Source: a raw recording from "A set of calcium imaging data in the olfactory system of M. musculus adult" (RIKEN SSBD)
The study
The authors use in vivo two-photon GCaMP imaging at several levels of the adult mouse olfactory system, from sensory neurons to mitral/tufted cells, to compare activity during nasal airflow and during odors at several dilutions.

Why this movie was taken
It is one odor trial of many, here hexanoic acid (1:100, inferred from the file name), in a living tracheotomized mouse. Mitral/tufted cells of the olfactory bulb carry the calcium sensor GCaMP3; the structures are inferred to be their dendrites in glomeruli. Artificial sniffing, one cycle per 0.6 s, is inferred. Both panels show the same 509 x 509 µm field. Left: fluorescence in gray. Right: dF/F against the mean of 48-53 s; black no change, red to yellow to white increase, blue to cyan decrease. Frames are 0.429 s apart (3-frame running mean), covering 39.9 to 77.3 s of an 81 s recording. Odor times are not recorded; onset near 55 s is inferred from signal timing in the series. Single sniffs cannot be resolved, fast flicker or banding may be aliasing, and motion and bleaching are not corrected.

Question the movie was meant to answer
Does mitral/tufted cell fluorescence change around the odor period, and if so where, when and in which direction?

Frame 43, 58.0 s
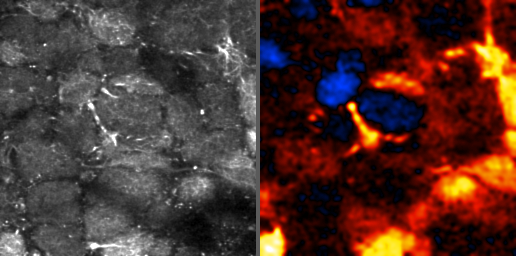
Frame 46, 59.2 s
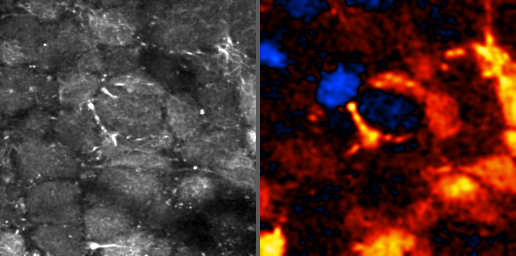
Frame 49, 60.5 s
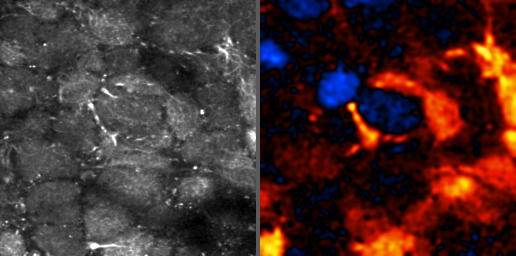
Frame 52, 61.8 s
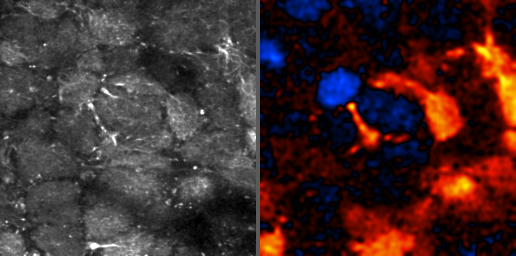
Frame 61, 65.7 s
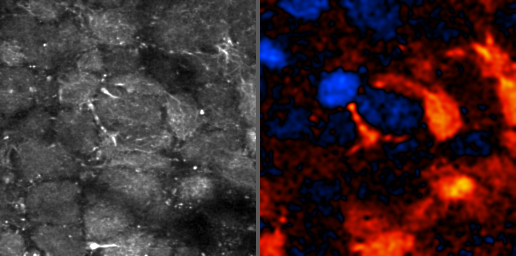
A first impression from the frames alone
A whole glomerulus joins about 2 s late and outlasts the rest of the odor map. Frames: this tuft rises above its surroundings from about 58 s, fills a sharp outline and reaches a plateau near 45% by about 61.4 s while early tufts weaken. It holds to about 70.0 s, after most early tufts collapse at 67.8-68.7 s, pauses near half its plateau, and reaches reference near 75.2 s. Delays at both onset and offset cannot come from GCaMP3 decay alone. The notes say two other trials repeat it. Established: slow, facilitating glutamate input occurs in some mouse glomeruli. Inference: slow receptor input, recurrent excitation among sister cells, or a gradual balance shift toward release from inhibition. The mid-decay pause hints at two components.

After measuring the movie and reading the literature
One glomerulus lags the odor, on and off
During a roughly 12-second puff of hexanoic acid, one odor-processing unit in the mouse smell center switches on about 2.5 seconds after its neighbors and fades 3 to 4 seconds after most of them stop, in three of three trials; its fading signal also carries a small ripple at the rate expected from the artificial sniffs.

Mitral and tufted cells of one glomerulus gather their dendrites into one tuft, so its brightness reports the output of one receptor channel. Hexanoic acid lights most responsive tufts within a second, and they weaken while the odor lasts. One sharply bounded tuft differs, and the first reader described it correctly.

In three of three trials it reaches half its peak 2.4-2.7 s after six early regions, peaks at 0.38-0.47, and falls to half 3.1-4.3 s after five of them. The sixth, at the bottom left, also decays slowly but starts early. Nearly all late-onset pixels, 1,418 of 1,427, lie in this tuft. Motion is negligible, neighbors with the same sensor switch off in about a second, and the three-frame average is far too short to create these lags. This is one glomerulus, one odor strength and one field.

The suggested second component is not supported. The pause is one step of a staircase of about 1.5 s period. A 0.6 s sniff sampled every 0.43 s should appear at 0.66 Hz, where the quick reference glomerulus ripples during odor. The late tuft shows this ripple during odor and in its tail, not before odor, in three of three trials. None of 200 control masks matched both its amplitude and its phase continuity in all trials, and averaged noise did not reproduce it.

Several results limit this. Ripple phase is similar when counted from odor onset or offset, so steps locked to the odor rather than to sniffs remain possible. Trial 2 is weak. The bottom-left tail has no such ripple, and another tuft active after odor has only a small one with shifted phase. Sniff times were not recorded, and a true 0.66 Hz rhythm looks the same as an alias.

I favor slow input that builds up and clears slowly and stays paced by sniffs, perhaps odor held in mucus or slow sensory neurons. The cause is untested. Self-sustained bulb activity modulated by airflow is not excluded. Release from inhibition may help the onset, since the core starts below its ring, but the collapse of early tufts brings no upward step.

The nearest work opened, on glutamate at the same dendrites, already reports slow facilitating rises, with hexanoic acid as an example, and prolonged returns after odor. Pharmacology points largely to sensory input, and slow glomeruli peaking after odor are known in interneurons. The source paper was not found. What is left as new is a repeatable single case, late at both ends, with a sniff-rate ripple in its tail.

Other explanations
1. Self-sustaining bulb activity (recurrent sister-cell excitation, slow transmitter action), about 20%. For: the tail outlasts the odor map; the bottom-left tail shows slow decay without ripple. Against: phase-continuous ripple in this tail. Airflow could modulate self-sustained activity, so not excluded.
2. Balance shift / release from lateral inhibition, about 15% as main cause. For: core starts below its ring and rises as early tufts fade. Against: the collapse of early glomeruli brings no upward step, though loss of odor drive at that moment could hide one.
3. Odor-locked steps, not sniff-linked, as the source of the staircase, about 25% (concerns the ripple only). For: similar phase from odor onset and offset. Against: frequency equals the expected alias and the quick glomerulus shows it.
4. GCaMP3 kinetics or saturation alone, under 3%: early ROIs with the same sensor are quick.
5. Motion, focus or neuropil spread, under 2%: shift 0.25 px or less, sharp outline, small early ring signal.
6. Movie processing: the 3-frame mean blurs edges by about 0.4 s and cannot make 2.4-2.7 s or 3.1-4.3 s lags in one tuft. Normalizing to 48-53 s and the unsubtracted offset change amplitude, not timing. Averaging weakens the ripple to about a fifth; averaged noise does not reproduce it. Aliasing does set its apparent period. The excerpt (39.9-77.3 s) covers both edges but hides late recovery.
7. A contaminant or mucus product reaching one receptor late: a form of the favored idea, untested.

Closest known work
Nearest: PMC8059884 (opened; Moran et al. 2021): glutamate onto mitral/tufted dendrites shows slow 'facilitating' rises (hexanoic acid is their named example) and prolonged increases returning slowly after odor; calcium in the same glomeruli matches. Same: odor, cell class, glomerulus-specific slow patterns. Differs: 2-4 s odors and a glutamate sensor; in the passages read, no single glomerulus described as late at both ends with a sniff-rate ripple in the tail. That combination is all that is left as new.
PMC8578712 (opened): blocking postsynaptic excitation reduces adaptation and leaves distinct slow patterns, pointing largely to sensory input; no such tail in passages read.
PMC6397951 (opened): glomerulus-specific calcium timing in juxtaglomerular cells, including slow-rising glomeruli that peak long after a 2 s odor. Same kind; other cells and odors.
PMC13066794 (opened): mitral/tufted activity after odor, mainly separate, anticorrelated OFF ensembles; here an ON response continues.
PMC3610170 (opened): sniff-aligned modulation of mitral/tufted signals, also outside responding areas.
PMC6826284 (search result only): tests of chromatographic odor sorption; not opened.
PMC3761593 (tried): odor afterimage paper, not available.

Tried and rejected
Correction: I first took phase differences between trials as support for sniff locking. Relative to odor onset they are small, and trials 2 and 3 differ little in absolute phase, so that argument is dropped.
One low-pass, two low-passes, delay plus low-pass and two-delay models fit worse than low-pass plus sigmoid. A spread from the neighboring early arc: no clear wave in the half-rise map. A second region late at both ends: not found; the bottom-left tuft is late only at offset. Smooth decay as the source of the ripple: leaks at most 0.004. Two-component reading of the pause: not supported.
Measurements against my reading: trial 2 ripple is weak; some control masks match amplitude (3 of 200) or phase (11 of 200) alone; a suppressed ROI also recovers late in two of three trials (half at 69.4 s).

